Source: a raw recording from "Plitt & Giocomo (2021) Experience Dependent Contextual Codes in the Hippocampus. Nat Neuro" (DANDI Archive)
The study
Head-fixed mice run virtual linear tracks whose appearance is blended between two extremes (morph 0 and 1) during two-photon imaging of hippocampal CA1 through an implanted cannula. The authors ask how prior experience shapes the representation of position and context.

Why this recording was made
It is one of many sessions, not chosen for its content. Awake female F5 (CaMKII-cre hemizygous) is in the frequent morph group, shown all morphs equally often. Excitatory neurons of the pyramidal layer express GCaMP6f (AAV1-CAG-FLEX), brighter as calcium rises. Left: fluorescence. Right: same field, rise above each pixel's clip median divided by local noise; fine speckle is noise. Lap 60 (morph 0.5) ends at 1.2 s; lap 61 (morph 0) runs 2.8-22.8 s; lap 62 (morph 0) from 24.4 s past the end. Rewards: 16.1 s (345 cm) and 34.2 s (261 cm). Mean speed is near zero at 16-18 and 34-36 s; lick bouts: 7.8-10.9, 14.4-19.0, 29.5-37.6, 39.6-39.9, 42.2-43.9 s. The clip is a 44.95 s excerpt, 140 frames about 0.32 s apart, each averaging 5 raw frames, then aligned and smoothed over neighbours, so brief events are blurred. Continuously active cells may be faint at right. Scale not recorded; orientation may be rotated or mirrored.

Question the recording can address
Which cells change fluorescence, when, and how does this relate to position, running, licking and reward across laps?

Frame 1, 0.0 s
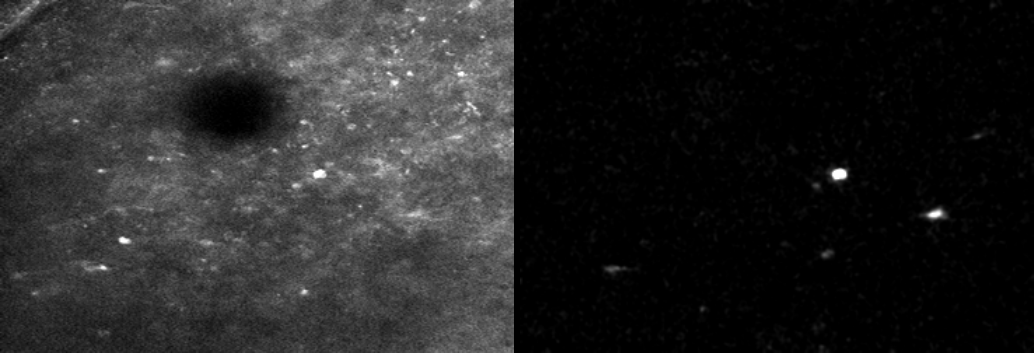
The CA1 pyramidal layer is sparsely active as the mouse nears the end of lap 60, an intermediate (morph 0.5) track. One compact cell near the middle of the field is far above its own clip median, and an elongated neighbour is also strongly raised. Only a few others are weakly up, among hundreds of cells probably present. Because GCaMP6f reports calcium entering with spikes, and decays over hundreds of milliseconds, these two have probably just fired bursts.

A bright cell on the opposite side of the field is absent from the change map, so its fluorescence is near its usual level: steady activity, high expression or poor health could explain that. The large dark patch is probably a vessel's shadow or a gap in the labelled layer.

In other work, CA1 pyramidal cells combine CA3 and entorhinal input, and many fire in restricted place fields that can remap when context changes. Local inhibition helps keep most of them silent at any moment; those interneurons are unlabelled here. The two active cells could be place cells for the track's end, but one moment cannot show that. The two morph 0 laps ahead, with rewards at different positions, can test whether cells follow position, stopping, licking or reward.

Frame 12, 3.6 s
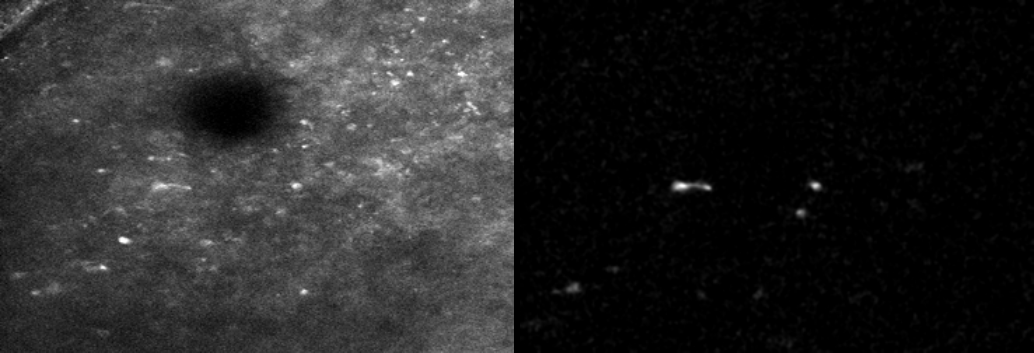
Activity passes from one small set of CA1 cells to another across the lap boundary. Late in lap 60 the elongated cell fades first, while the compact cell stays high until about 1.3 s, longer than one GCaMP6f decay would explain, so it probably kept firing. A cell at the field's edge peaks around then, so the cells are active in a staggered order, as place cells with successive fields near the track's end would be.

Between laps nearly all raised signals subside, leaving the labelled population close to baseline by 2.3-2.9 s. Losing the track's visual cues could remove the drive to these cells.

By 3.6 s, early in lap 61, a different group has risen: an elongated structure below the dark patch, perhaps one cell with its process or two neighbours, and two compact cells near the middle. One of these was faintly up at 0.0 s, so the sets may overlap. No licking or reward accompanies either group, which favours position or lap onset; lap 62 offers a repeat of the start.

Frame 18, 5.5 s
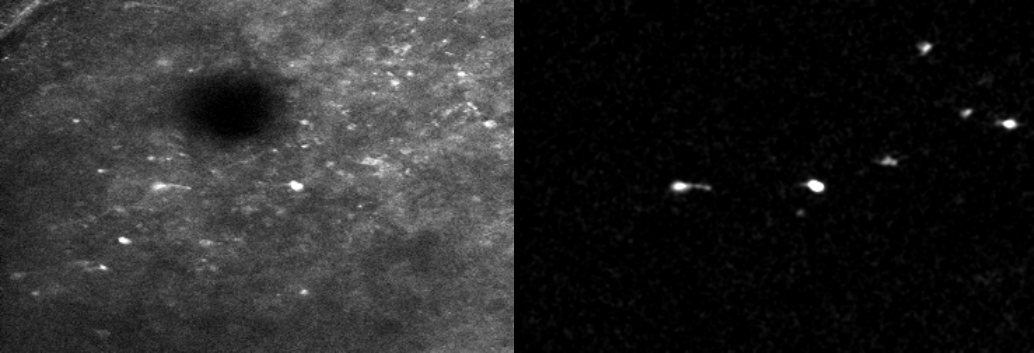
CA1 activity is being handed on through staggered, overlapping cells as the mouse moves into lap 61, as expected if successive place fields are being crossed. A cell far from the dark patch peaks first, near 3.9 s, and is almost gone by 4.5 s. The elongated structure and the lower of the two middle cells peak around 4.2 s and then decline, while a cell beside the dark patch rises and fades within about a second. By 5.2-5.5 s a new, scattered set comes up on the opposite side of the field.

The two middle cells began together but have parted: one is nearly back to baseline, while its neighbour stays strongly raised, probably through continued firing. Closeness in CA1 therefore does not guarantee shared timing here.

The elongated structure's two parts rise and fall together, favouring one cell with its process, though correlated neighbours remain possible. Licking has not begun, so it cannot explain this sequence; elapsed time or running still could.

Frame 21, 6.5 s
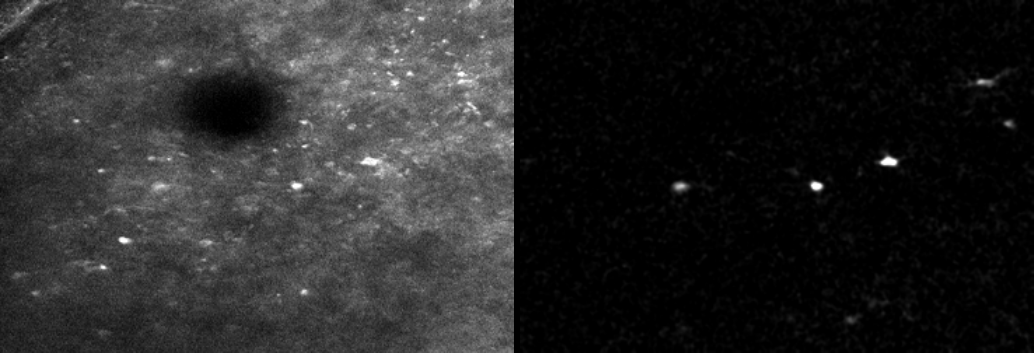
CA1 activity moves on again as the mouse continues through lap 61, with each cell following its own time course. The angular cell between the middle cell and the scattered group goes from weakly to strongly raised between 5.5 and 5.8 s and stays there through 6.5 s, outlasting the usual decay of a single brief burst, so it is probably still firing. The scattered cells do not behave as one assembly: two fade almost completely by about 6.1 s, while the one nearest the field's edge holds until 5.8 s and then falls. A further cell with a branching process is just emerging at 6.5 s.

The middle cell has now been raised for about three seconds. Mean speed is still 48 cm/s between 4 and 6 s, so the mouse crosses roughly a metre of track meanwhile; slow running cannot explain the duration, and a broad place field plus indicator decay fits better. In the elongated structure, the thin part fades before the compact body. If this is one cell, faster calcium clearance from a thin process could explain that, as could weaker signal sinking into noise. Licking has still not started.

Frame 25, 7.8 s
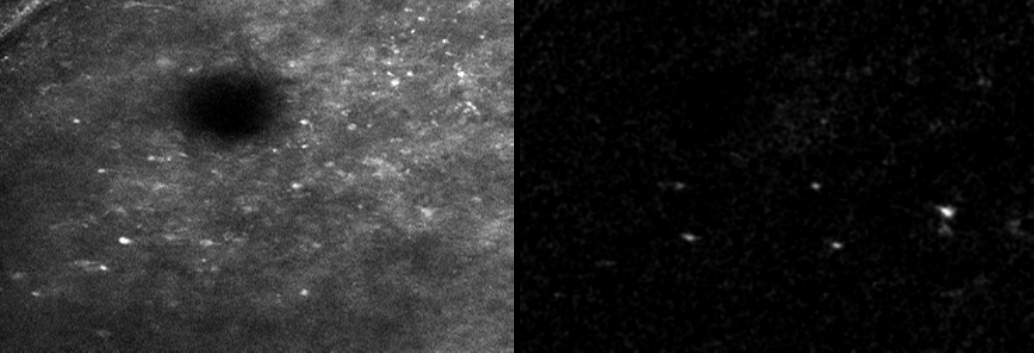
CA1 hands activity to another set of cells just before licking begins. The angular cell holds until 6.8 s, then falls almost to baseline by 7.4 s, as expected if its firing stopped abruptly and GCaMP6f calcium signal decayed. The cell with the branching process peaks near 6.8 s and has nearly faded by 7.8 s. The middle cell declines more gradually, so its firing probably tapered off rather than stopping at once.

Meanwhile, two adjacent structures rise out of step: the lower leads at 7.1 s, but the upper overtakes it and is strongest at 7.8 s. That favours two neighbouring cells over one. Two other cells, on either side of the middle cell, also climb by 7.8 s. Faint diffuse change beside the dark patch could be neuropil or a slight focal shift, but these staggered time courses argue against a shift driving everything.

The new set starts rising before the lick bout recorded from 7.8 s, so licking itself did not trigger it; position or anticipation could.

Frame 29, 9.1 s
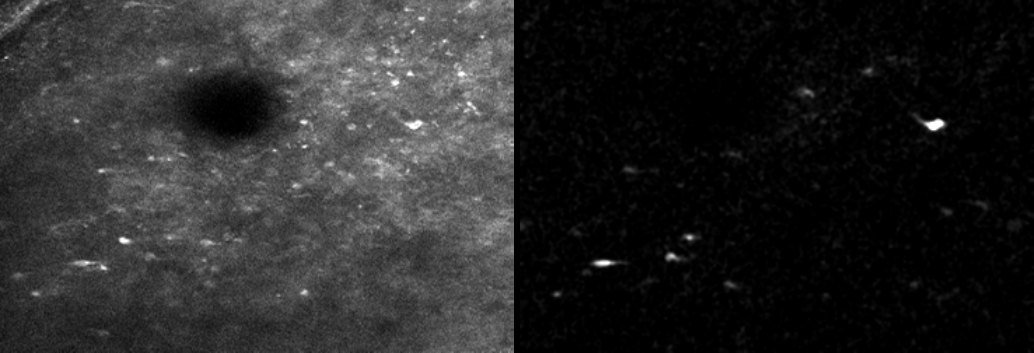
CA1 recruits a new set of cells as licking gets under way, while the previous set winds down. The strongest is a cell with a process, on the far side of the field from the dark patch. It emerges at 8.1 s, jumps by 8.4 s and stays high through 9.1 s, so it is probably firing a sustained series of bursts. Its process shows more clearly as the soma stays high; spikes invading a dendrite could explain this, or a weak signal finally clearing the noise. Across the field, an elongated cell climbs more gradually. Near it, one compact cell holds until 8.7 s and then fades as its neighbour appears.

Of the adjacent pair, the lower loses its signal first while the upper stays strong until 8.4 s, which strengthens the two-cell reading.

These new rises follow lick onset, so licking could contribute. However, their staggered starts within one continuing bout argue against a single shared lick signal; successive positions fit better.

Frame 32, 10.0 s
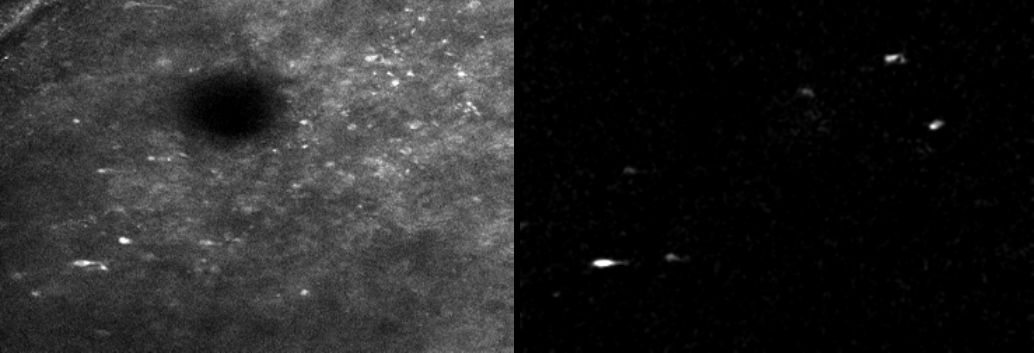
CA1 keeps passing activity between cells while licking continues unrewarded, and its active set narrows to a few strongly raised cells. The cell with a process stays high through 9.4 s, then declines steadily to 10.0 s. Its process drops out first, by 9.7 s, as in the elongated structure earlier; faster dendritic calcium clearance or a weaker signal sinking into noise would both fit. The soma's gradual fall probably reflects firing that has stopped or slowed, followed by GCaMP6f decay.

As it fades, a cell farther toward the field's edge climbs from barely detectable at 9.1 s to clearly raised at 10.0 s. Across the field, the elongated cell strengthens by 9.4 s and holds, so it is probably still firing. Of the compact pair beside it, one is nearly gone by 9.7 s, while the other peaks near 9.4 s and then wanes.

Cells rising, holding and falling within one lick bout further weaken a common lick drive. Successive place fields remain the better explanation, though elapsed time is not excluded.

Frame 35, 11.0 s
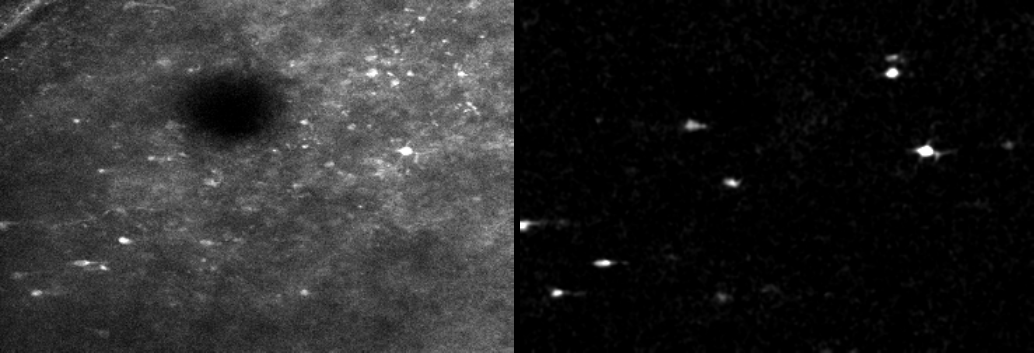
CA1 recruits its next set of cells more nearly together than before, with six scattered cells rising within about 0.7 s as the lick bout ends. The strongest lies beside the fading cell with a process. It appears at 10.3 s, is intense by 10.7 s and shows short processes, consistent with strong bursting that raises calcium in its proximal dendrites. A cell at the opposite field edge and another nearby start weakly and climb by 11.0 s, while two beside the dark patch, on its side away from the strongest cell, emerge at 10.7 s.

The cell toward the field's edge peaks near 10.3 s and then fades, as an immediate neighbour rises from 10.7 s and is intense by 11.0 s, so two separate cells bridge the old and new sets. The elongated cell, raised since about 8.7 s, dims only slowly.

These rises begin before licking stops at 10.9 s, so the stop did not trigger them. Several overlapping place fields could explain the cluster, as could a shared input or a change in running; lap 62 can test whether it recurs at the same position.

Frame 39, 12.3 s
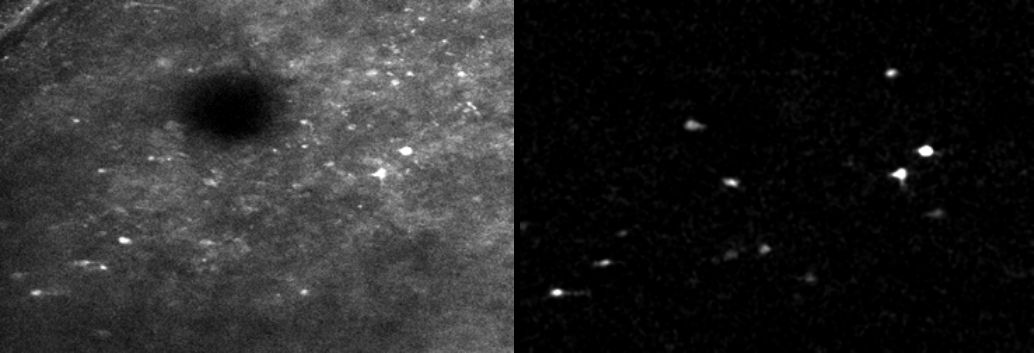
The CA1 cells that rose almost together now drop out at different times, so their shared onset looks more like overlapping place fields than one common event. The cell at the opposite field edge falls first and is almost gone by 12.0 s. The two cells beside the dark patch peak between 11.3 and 12.0 s, and one is clearly waning by 12.3 s. The cell that took over near the field's edge dims from 12.0 s, while the elongated cell, fading slowly since about 10.3 s, is weak by 12.3 s. The strongest cell stays high throughout, so it is probably still firing, although its short processes lose signal by 12.3 s.

Beside it, a triangular cell with a short process goes from barely detectable at 11.3 s to intense by 12.3 s, as expected if successive bursts build up calcium. Several weaker cells emerge below the middle from about 12.0 s.

Licking stopped at 10.9 s, so neither the sustained nor the new activity requires it. Position remains the better candidate, with speed and elapsed time unresolved.

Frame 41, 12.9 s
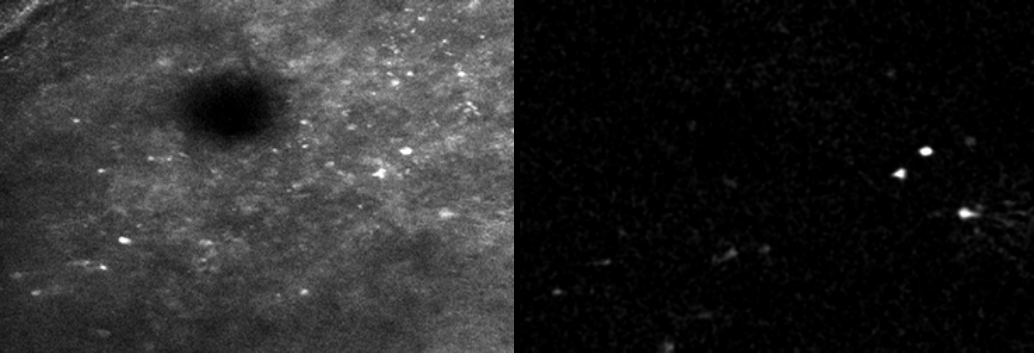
CA1's active set shrinks sharply while one newly recruited cell fires so strongly that calcium appears to fill its dendrites. This cell, toward the field's edge beyond the two neighbouring bright cells, is barely raised at 12.6 s and intense by 12.9 s. Fine branches fan out from one side of its soma as it brightens, so they are probably its dendrites, though fibres from other cells could contribute. A high-frequency burst whose spikes invade the dendrites could explain this. So could a dendritic plateau potential, which in other work can create new place fields, but one event cannot show that here.

Most of the other cells fade together to near baseline, probably after their firing stopped. The two bright neighbours persist, but the triangular one loses its short process and weakens, so its firing has probably slowed. A few faint cells remain below the middle.

No licking or reward accompanies this handover. If the new cell already has a place field here, lap 62 should reactivate it at the same position.

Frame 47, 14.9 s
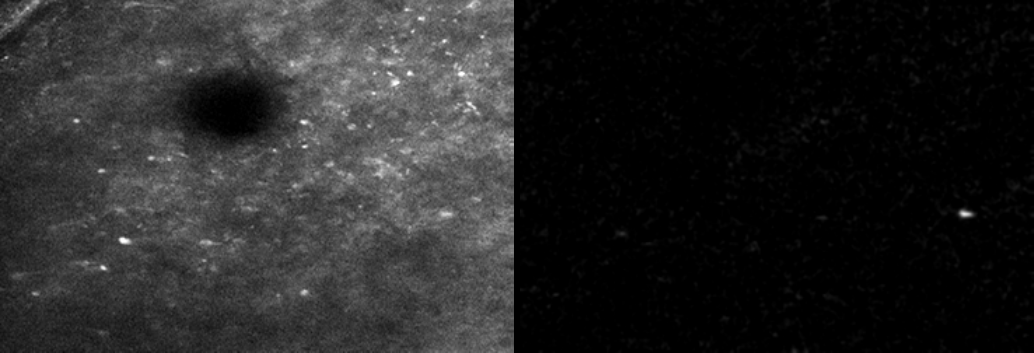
CA1's active set collapses almost to one cell as the mouse approaches the point where it will stop for reward, with little replacing the cells that drop out. The cell with the dendritic fan strengthens until about 13.3-13.6 s. Its branches then lose signal, nearly all by 14.2 s, while its soma dims gradually through 14.9 s. This fits a strong burst followed by calcium clearance and GCaMP6f decay; its size and length could reflect a plateau potential, but calcium alone cannot show that.

The two bright neighbours fade smoothly, the compact one ahead of the triangular one, as expected if both had stopped firing. A round cell beside the dendritic cell and another near the middle rise only modestly around 13.3-13.6 s and are almost gone by 14.6 s.

Licking resumes at 14.4 s without recruiting an obvious new group, further evidence against a general lick drive. Slowing toward the stop could contribute to the quiet, as could few place fields here.

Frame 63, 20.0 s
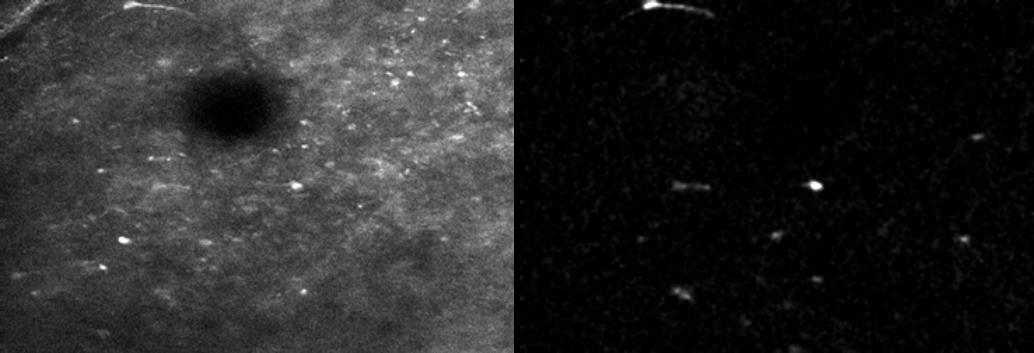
CA1 recruits cells again as the mouse stops for reward, and two of them are strongly active on both sides of the stop. By 15.8 s, before reward at 16.1 s, a strongly raised cell in the field's lower part is joined by weaker cells. By 16.5 s its partner nearer the middle is stronger. Most signals are gone by 17.5-17.8 s, yet both cells are strong again at 19.1 s. Their place fields may span the stopping point, with firing reduced while the mouse stands still, as in other work on head-fixed mice [PMC13400744]; reward approach and departure could also explain this.

A cell toward the far edge does the opposite, rising after reward and peaking at 17.1-17.5 s, so stillness or reward consumption may drive it. A close neighbour of the lower cell peaks at 18.4 s.

By 20.0 s, after licking ends, another group is up. An edge cell brightens along its long process, suggesting activity spreads into it. The compact middle cell from early lap 61 is intense again, with the elongated structure faintly raised beside it, although the mouse is now near 375 cm rather than 70-200 cm. Neither therefore follows one fixed position; several fields or an input linked to running onset are possible. Licking continued through the dip, so it alone cannot explain the pattern.

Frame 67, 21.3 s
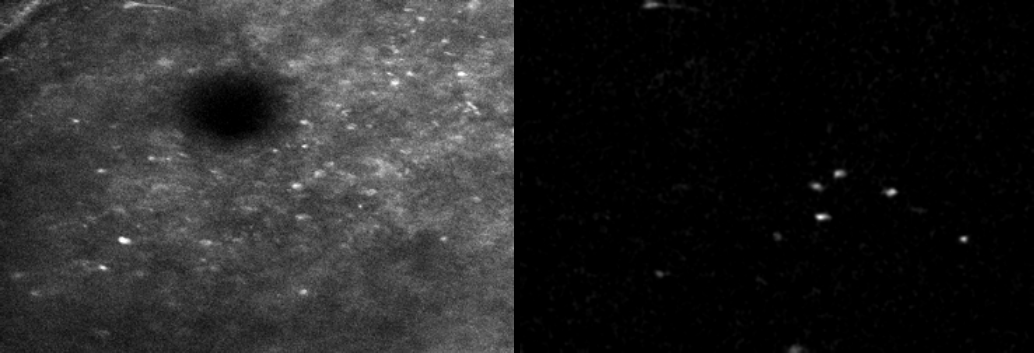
CA1 hands activity on in two overlapping steps as the mouse heads for the end of lap 61, with licking over and the reward five seconds past. First, a cell toward the field's edge, a second cell farther up that side and one below the compact middle cell jump from weak to strong by 20.4 s. The first cell briefly shows faint branches, probably dendrites filling with calcium during a burst; they are largely lost by 21.0 s, while its soma dims more slowly.

Then three more cells emerge around the middle cell: the lower is strong by 21.0 s, and the other two climb to 21.3 s. One of these two is the compact cell that was intense at the end of lap 60. It was raised there from 362 cm onward and is raised here near 405-415 cm, so it returns to the same stretch of track although the two laps have different morphs. The middle cell declines gradually over this second step, so its firing has probably slowed or stopped. The long process of the edge cell fades along with its bright body.

These staggered rises need neither licking nor reward delivery. The returning cell favours a late-track place field, although running after the stop or approach to the lap's end could also contribute.

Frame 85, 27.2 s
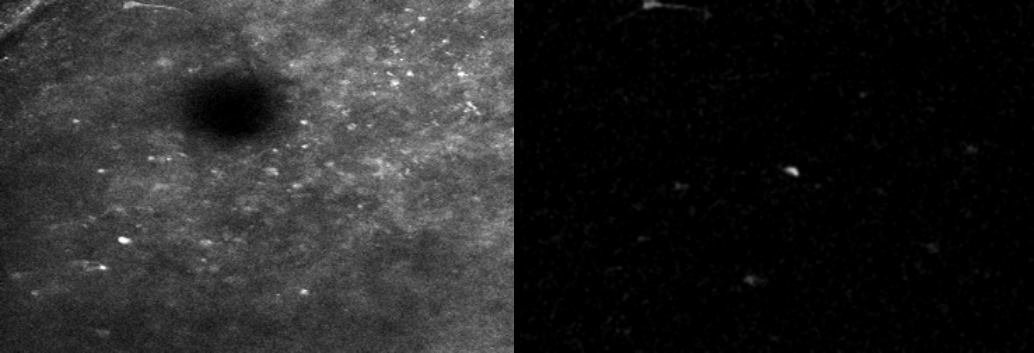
CA1 ends lap 61 with two neighbouring cells bursting in turn, then starts lap 62 with small, brief groups. The earlier group around the middle fades by 22.3 s as one cell becomes intense. From 23.0 s an immediately adjacent cell takes over and is strongest at 23.3 s, just after the lap ends. Short branches show around it, so calcium has probably filled proximal dendrites; a burst or plateau potential could do this. It is nearly gone by 24.3 s, so its firing probably stopped abruptly. The quiet seen at the previous lap boundary is therefore not a rule.

The elongated structure below the dark patch and the middle cell, which rose together early in lap 61, rise together again by 23.3 s and peak at 23.6-23.9 s. This recurrence suggests a shared input, perhaps linked to the lap's start, but it begins before the recorded onset, so track position alone does not explain it.

Three neighbouring cells then peak in turn at 24.9, 25.2 and 25.5 s and fade within about a second. That order, with no dimming of steady cells around them, makes a local focal shift unlikely. By 26.5 s a cell below the dark patch takes over, and by 27.2 s the edge cell with the long process returns, so it is not confined to late-track positions.

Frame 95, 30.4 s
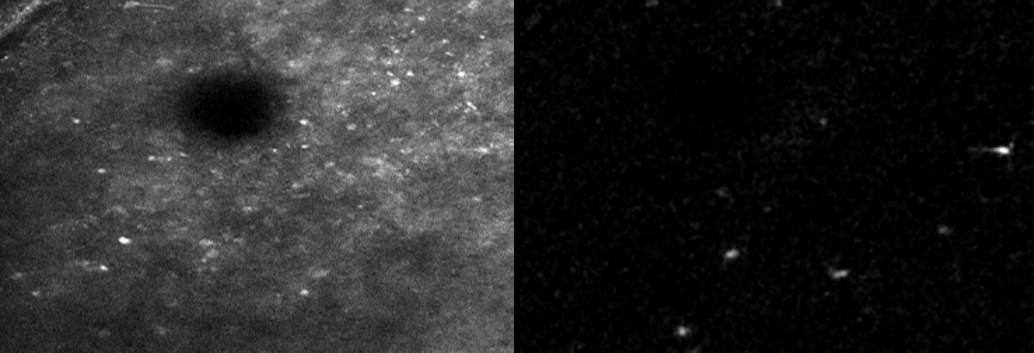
CA1 replaces the opening set of lap 62 with staggered activity, most strikingly between two adjacent cells near the field's far edge. The cell below the dark patch is almost gone by 27.8 s, so its firing had probably stopped, and a cell in the lower field peaks only briefly at 28.1 s. The far-edge cell climbs slowly, then becomes intense by 28.8 s with a short curved process, consistent with bursting that fills a proximal dendrite.

As it falls by 29.4 s, its neighbour strengthens and becomes intense by 30.4 s. A thin process links them, but their opposite time courses favour two cells, with the process probably belonging to the later one. A rounder cell below holds through 29.8 s before waning, while three others strengthen by 30.4 s.

The second far-edge cell is already up before licking resumes at 29.5 s, so licking did not trigger it. The rounder cell shares its site with the lower of lap 61's adjacent pair, and both events fall near 190-200 cm. It is weak both times, so it is only a candidate for one cell keeping its position across laps.

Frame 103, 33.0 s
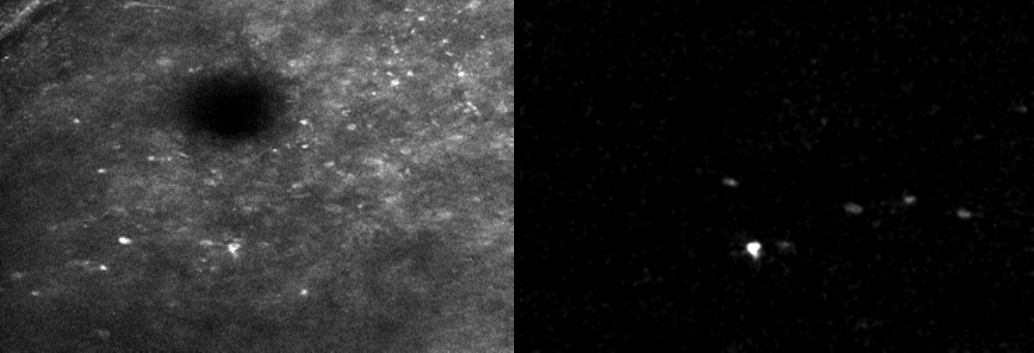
CA1 passes through a brief lull and then recruits a new set of cells as the mouse approaches its next reward. A lower-middle cell is intense by 30.7 s and a cell above it peaks near 31.4 s. Both then weaken, along with the second far-edge cell and others, leaving only faint activity at 32.0 s. Their firing had probably stopped or slowed, and little new drive replaced it at first.

By 32.7 s two other cells are strong, each close to one of those just active but in a different place. The upper was already faintly up at 32.0 s and is waning by 33.0 s. The lower keeps strengthening and shows a short process, as expected if bursting fills a proximal dendrite. Three more cells toward the far edge come up in a staggered order.

Licking spans both the lull and this recruitment, so it does not set their timing. Reward comes only at 34.2 s, so its delivery cannot have caused these rises; position or reward anticipation could.

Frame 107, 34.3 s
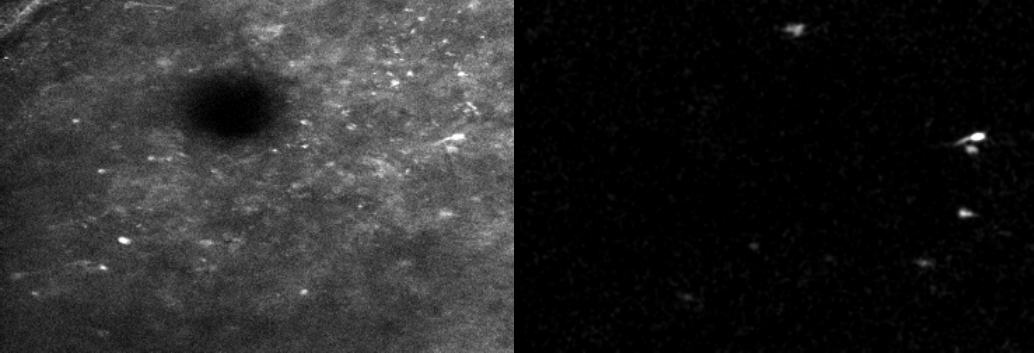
CA1 hands activity to a strongly bursting cell near the far edge just before the mouse is rewarded. This cell is barely detectable at 33.0 s, clear by 33.3 s and intense from 33.6 s. Its long process brightens with the soma and faint branches briefly show on the opposite side, so calcium has probably entered its dendrites. Sustained bursting or a plateau potential could explain this. It is not lap 61's cell with the dendritic fan. Its site was active late in lap 61, near 385 cm, and again at the start of lap 62, so it is not tied to one position.

The lower cell fades from 33.6 s and is almost gone by 34.3 s, so its firing has probably stopped. Of the three cells toward the far edge, one is lost by 33.3 s, the second fades after 33.6 s and the third stays up. The third has the site and short process of the fan cell. It rises here near 250 cm, some 40 cm earlier on the track than in lap 61, but again ahead of reward, so position and reward approach both remain possible.

A cell beyond the dark patch climbs from 33.6 s, so reward at 34.2 s did not start its rise. A close neighbour of the bursting cell is faint at 34.0 s and stronger by 34.3 s; temporal smoothing leaves its timing relative to reward uncertain.

